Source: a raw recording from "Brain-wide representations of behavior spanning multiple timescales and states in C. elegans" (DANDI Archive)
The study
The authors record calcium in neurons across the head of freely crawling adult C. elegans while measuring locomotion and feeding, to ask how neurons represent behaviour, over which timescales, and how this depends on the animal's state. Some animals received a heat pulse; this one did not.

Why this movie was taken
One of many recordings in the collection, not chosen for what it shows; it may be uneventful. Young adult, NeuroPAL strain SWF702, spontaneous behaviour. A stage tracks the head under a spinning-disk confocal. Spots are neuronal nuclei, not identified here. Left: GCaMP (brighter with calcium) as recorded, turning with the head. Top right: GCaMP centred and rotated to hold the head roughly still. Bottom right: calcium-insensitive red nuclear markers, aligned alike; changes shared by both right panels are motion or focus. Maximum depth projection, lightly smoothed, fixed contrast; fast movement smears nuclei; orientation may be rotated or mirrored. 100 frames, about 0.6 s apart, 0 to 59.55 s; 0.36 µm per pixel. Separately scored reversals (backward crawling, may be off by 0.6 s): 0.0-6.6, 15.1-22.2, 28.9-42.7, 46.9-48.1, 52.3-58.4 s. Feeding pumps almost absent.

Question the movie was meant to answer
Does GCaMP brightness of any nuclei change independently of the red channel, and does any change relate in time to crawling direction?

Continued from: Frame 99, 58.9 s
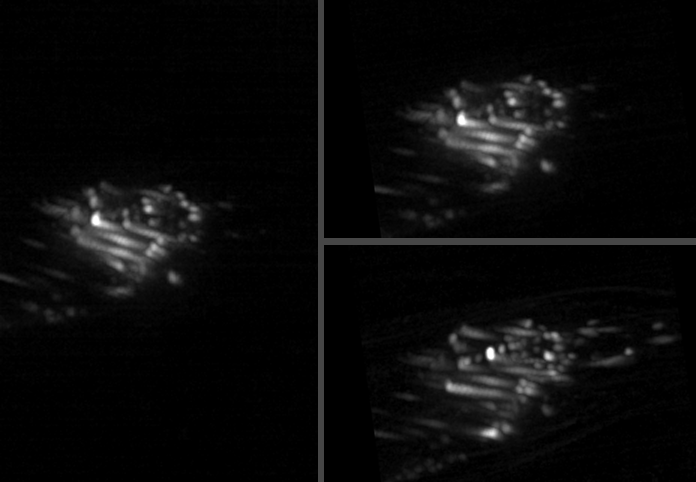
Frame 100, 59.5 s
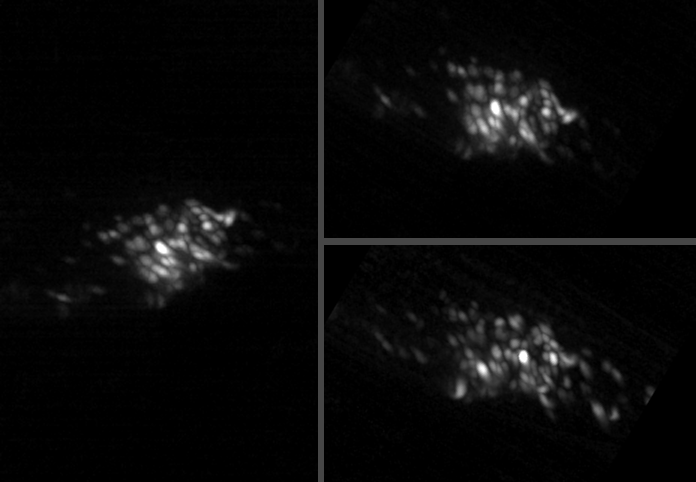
The worm leaves its ventral turn and probably starts forward crawling again. Its head rotates by roughly 40° in one step while the nose dips mildly toward the ventral side, as expected if the deep fold gives way to ordinary steering bends. Nuclei sharpen and the ganglia look compact in both channels as movement slows.

The central neuron is clearly brightest again and lies the same distance behind the strong red nucleus as at 58.9 s, so that uncertain match very probably holds. The isolated nucleus no longer stands apart, and streaking and crowding prevent a reliable ratio. Bright front-edge nuclei crowd together, so no calcium rise is clear.

Over the minute, the best candidate independent of red is the isolated ventral nucleus. Relative to red it climbs through each of the four long reversals and falls through the forward periods between them, so it does relate to crawling direction, as a slow build-up and decay. Its conspicuous flares at turns are largely shared by red. It may be a neuron active during reversals or toward their end, but needs identification and tracking in three dimensions.

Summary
Head neurons of this worm gather around the nerve ring, where their processes exchange signals that select movement and drive muscle. Calcium entering an active neuron brightens its nuclear GCaMP. The worm made five scored reversals, with short forward runs between them. Its head bent from flank to flank, probably through alternating muscle contraction; one cycle took about 4 s at 30-34 s, and bending then slowed as backward speed fell. Sharp or deep turns accompanied the end of the four long reversals (about 6.6-8.4, 20.5-22.9, 42.1-45.7 and 55.9-58.3 s). The later folds went to the same, apparently ventral, side, and reoriented the worm.

An isolated nucleus at the ventral edge of the ganglia gained GCaMP relative to red through every long reversal and lost it during the forward periods. Its raw flares at turns were largely shared by red, so they are mostly depth or motion. Several front-edge neurons brightened for about 9 s (43.9-52.9 s) while red there stayed nearly level. One central neuron stayed bright in both directions, apart from losing its lead at about 46.9-52.3 s, but it sits at the display ceiling, which hides moderate changes.

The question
Yes, for at least one nucleus. The isolated nucleus's GCaMP-to-red ratio rises in reversals (about 1.2 to 1.8 by 6.6 s; 0.7 to 1.4 at 15.6-22.3 s; 0.9 to 1.7-1.8 at 30.1-42.7 s; 0.7 to 1.4 at 52.3-58.3 s) and falls between them (to 0.7 by 15.6 s, 0.9 by 28.3 s, 0.7 by 52.3 s). Red shows no consistent trend across these intervals, and similar red levels occur with ratios from 0.7 to 1.4. The link is to direction as a slow build-up and decay, so mean levels in the two states differ little. The brief reversal could not be tested, because the nucleus could not be followed then. The front-edge neurons also changed independently of red: they rose about 1 s after the long reversal ended, outlasted the brief one and fell after the next began, but showed no such rise in the first two forward runs. The central neuron's drop at 46.9 s was mostly shared by red. Overlap, rolling and projection still call for three-dimensional tracking of each nucleus.

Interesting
1. The isolated nucleus may belong to a neuron whose calcium builds during backward crawling and peaks near its end. It could promote the reversal, prepare the turn, or carry a slow trace of time spent reversing; indicator kinetics would also smooth a faster signal. In another worm of the same strain (rec_16049371), a nucleus at the ventral edge behaved similarly in two full reversals. In other work AIB, AVA and RIM are active during reversals, and AIB, RIB and RIV during the turns that follow (PMC8570696). Confidence: moderate to high for the direction link, low for its identity and role. Test: NeuroPAL identification, then silencing or activating it during reversals.

2. The four reversals lasting 6 s or more ended in sharp or deep turns, whereas the 1.2 s reversal showed only a head swing. Other work finds long reversals more likely than short ones to be followed by an omega turn (PMC8570696); a signal that builds through the reversal could be one way to link its length to a turn. Confidence: low, with one short reversal. Test: optogenetic reversals of varied length while recording this neuron.

3. The front-edge neurons' shared, lasting rise began in the deepest turn and could mark a change of state or head-motor drive in one forward period. Confidence: moderate that it is calcium, low for its meaning. Test: ratio traces over longer recordings, with a calcium-insensitive GFP control.

